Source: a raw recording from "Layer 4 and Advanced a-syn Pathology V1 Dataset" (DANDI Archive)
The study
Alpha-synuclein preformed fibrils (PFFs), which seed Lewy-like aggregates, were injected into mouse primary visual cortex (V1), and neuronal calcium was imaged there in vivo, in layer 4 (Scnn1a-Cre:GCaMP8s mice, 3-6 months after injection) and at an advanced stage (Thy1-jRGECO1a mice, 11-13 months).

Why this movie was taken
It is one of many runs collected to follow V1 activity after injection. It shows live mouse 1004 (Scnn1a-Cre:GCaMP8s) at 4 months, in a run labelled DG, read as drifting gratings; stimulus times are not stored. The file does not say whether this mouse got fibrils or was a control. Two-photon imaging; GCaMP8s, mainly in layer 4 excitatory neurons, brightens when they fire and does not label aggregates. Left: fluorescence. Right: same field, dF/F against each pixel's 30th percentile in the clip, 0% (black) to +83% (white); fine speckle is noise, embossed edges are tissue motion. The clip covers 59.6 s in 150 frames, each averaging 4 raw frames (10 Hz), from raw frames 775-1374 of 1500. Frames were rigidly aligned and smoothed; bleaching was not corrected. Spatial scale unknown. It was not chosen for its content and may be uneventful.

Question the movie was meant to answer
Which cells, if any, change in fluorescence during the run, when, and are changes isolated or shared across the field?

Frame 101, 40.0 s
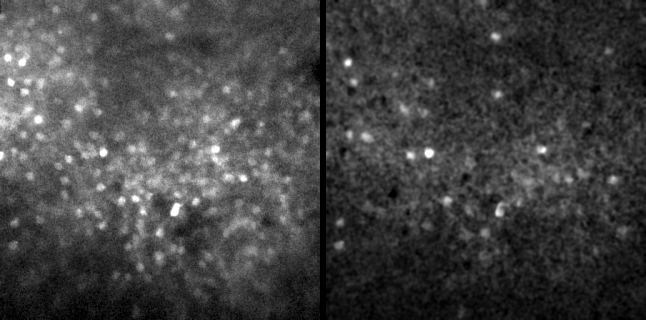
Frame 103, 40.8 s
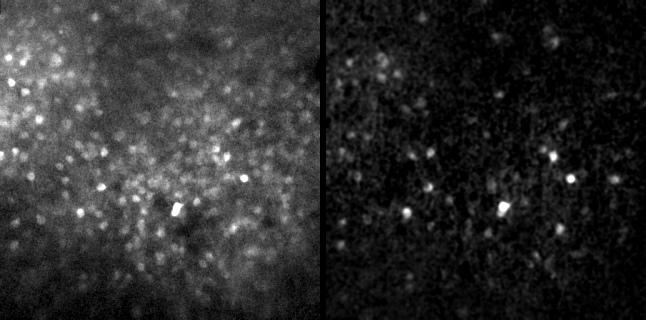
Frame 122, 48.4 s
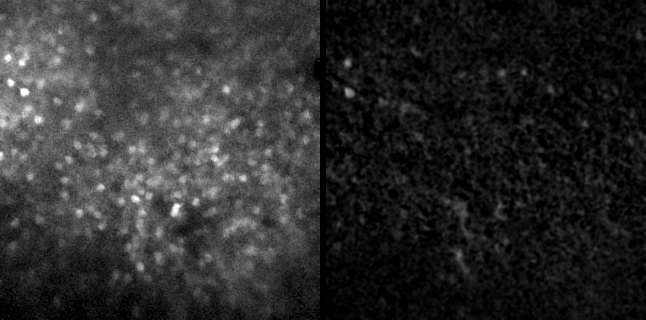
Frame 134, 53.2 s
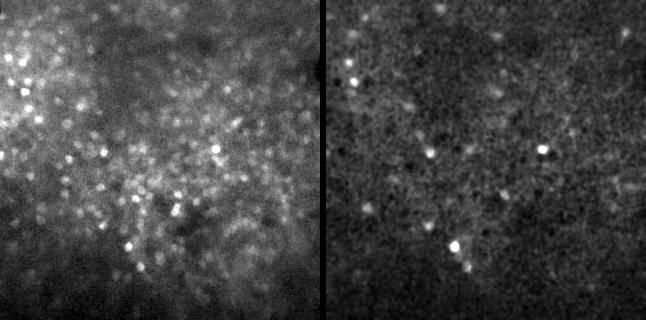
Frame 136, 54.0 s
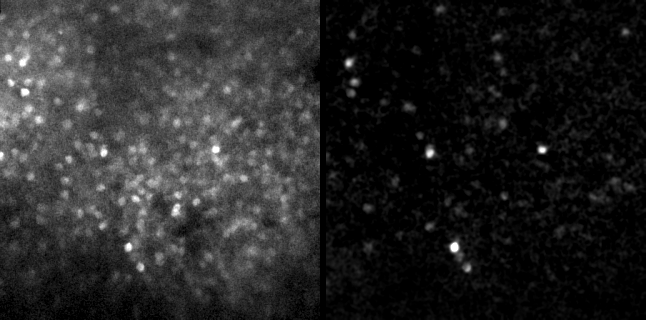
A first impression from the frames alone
One set of widely separated neurons seems to be re-engaged in a similar order about 12-13 s later. Seen, by matching positions across the contact sheets: the lower soma and two bright-cluster somata are strong at 38.8 s, and the left-of-centre and right-hand somata are strong with the 40.0 s rise. The same lower soma leads at 50.8 s, the same two cluster positions are active at 52.4-53.2 s, the right-hand soma is strong from 52.0 s and the left-of-centre soma at 53.2-54.4 s. The notes describe these spells separately and do not link them. Inference: a repeating grating, or the same orientation drifting the opposite way, could recall one ensemble. Spontaneous replay of a recurrent layer 4 assembly is also possible. Caveats: I picked the match after seeing the movie, 63 somata respond more than once, and the bursts that follow differ (lower central cells after 40.0 s, lower pair after 53.2 s).

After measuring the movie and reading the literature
Five neurons fire twice, but no replay shown
Five scattered visual-cortex neurons were each bright in two periods 12-13 seconds apart, but only four of them newly switched on in matching order, and a set that well matched turns up in about half or more of randomised versions of the same data, so a replayed sequence is not shown.

What could not be tested comes first. The grating explanation needs stimulus times, which are not stored; a replay claim needs many repeats, and this clip has two. The order test could be run and came out against the claim.

The events themselves are real. Of 403 segmented regions, 210 were active. All five named somata are bright in both spells, with footprints superimposed to half a pixel and residual motion of at most 0.4 px. Averaging, cropping or display scaling would not create such cell-shaped events, but four-frame averaging makes ties in order, and the clip shows only 600 of 1,500 frames.

The repeat is looser than described. Four of five cells newly re-engaged. One cluster cell switched on at 46.4 s, before the supposed leader, and stayed on. The leader's biggest event was at 31-34 s, and the right-hand cell had a comparable episode at 20.4 s. Four cells keep their order, with a tie; over the nine strong shared cells the rank correlation is 0.49 (p=0.18), and over shared onsets it is slightly negative.

Forty of 210 cells were strong in the first window, 25 in the second, nine in both against 4.8 expected. Named in advance, these windows would pass: concordance p=0.01-0.02. They were not named in advance. Allowing a search over lags of 30-36 frames, 47% of independently shifted surrogates contain a match as good (six cells); over 24-44 frames, 70% do. Outside the chosen spells the five cells hardly correlate (0.058, p=0.19). Without them overlap is at chance, though that test is partly circular. Five added noisy repeats would have raised the score from six to nine, so a broad return should have been visible; one of three or four cells would not.

Measurements against my reading remain. Population similarity exceeds the shift null broadly up to about 14 s, and another window pair in this clip recurs more than chance. All onsets show weak 4 s phase preference (p=0.04), matching the rhythm of other grating runs, although the five cells do not (p=0.47). I therefore give selection after the fact about 70%, a small tuned subset 25%, and ordered replay 3% or less.

Same-mouse fields do not register, so repetition elsewhere is untestable. No source paper was found. Recurring V1 ensembles are established in layer 2/3 with many repeats (PMC8376248). Nothing here bears on fibril pathology, as treatment is unknown.

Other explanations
1) A few similarly tuned cells recalled by the same or opposite grating (about 25%). For: right and left-of-centre rise together in 3 spells; significant if the windows were fixed in advance; all onsets in this clip show weak phase preference at 4 s (R 0.19, p=0.04), and 12 s is three such cycles. Against: the 16 onsets of the five cells show no 4 s phase preference (p=0.47); the unrestricted period search is not significant here (p=0.17). The deciding test, alignment to stimulus times and orientation, cannot be run: times are not stored.
2) Spontaneous ordered replay of a recurrent assembly (<=3%). Against: order p=0.18-0.22, tau -0.21, cluster-1 breaks it. Needs many repeats and a spontaneous run in the same field, neither available.
3) Motion, focus or brightness artefact (<=2%). Against: matching footprints, <=0.4 px shift, local background subtraction. Field mean does correlate with sharpness (-0.76), so diffuse flashes were not used.
4) Different neighbouring cells (<=2%). Against: centroids within 0.5 px; weakest for the right soma (r=0.59).

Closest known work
Nearest: PMC8376248 (opened by keyword passages; mouse V1 layer 2/3, gratings and spontaneous activity): ensembles recur within and across sessions more than in shuffled activity, with circular shifts defining significant coactivity; sequence persistence was examined with seqNMF. Same: recurring V1 groups and a circular-shift null. Different: layer 2/3, many repeats, known stimuli, whole-population detection. Nothing is left as new here: the layer 4, two-repeat case is not above chance after the search. 
PMC8643497 (opened by keyword passages; alpha-synuclein PFF mice, S1 layer 2/3): pairwise correlations raised during whisking, unchanged when stationary; no ordered repeats in the passages read. 
PMC7092962 (abstract opening only): grating responsiveness rises with depth to layer 4 in mouse V1. 
PMC2599887 (abstract opening only): whether precisely repeated intracellular patterns exceed chance.

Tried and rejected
Population-vector similarity for all time pairs: claimed pair high (94th percentile) but not exceptional. Lag profile: the bump near 12 s also appears in per-cell-shifted data, so its shape comes at least partly from single-cell autocorrelation; the observed curve still lies above that null broadly. Onset overlap at three thresholds with hypergeometric, swap and circular nulls: no excess, p=0.11-0.72. First injection control used exact copies and was generous; repeated with noise and jitter. The 98% surrogate figure searched far more lags than the reader did; the 47-70% figures are the fairer ones. Rhythm test: weak. Cross-run matching: fields do not register. The stronger recurrence at frames 5-17 vs 33-45 was noticed during the scan and not followed up. Processing: clip cut to 600 of 1,500 raw frames (other repeats unseen), 4-frame averaging (0.4 s, hides finer order and makes ties), and a within-clip 30th-percentile display (exaggerates late bright cells); traces were taken from the left panel after undoing gamma, without that display.

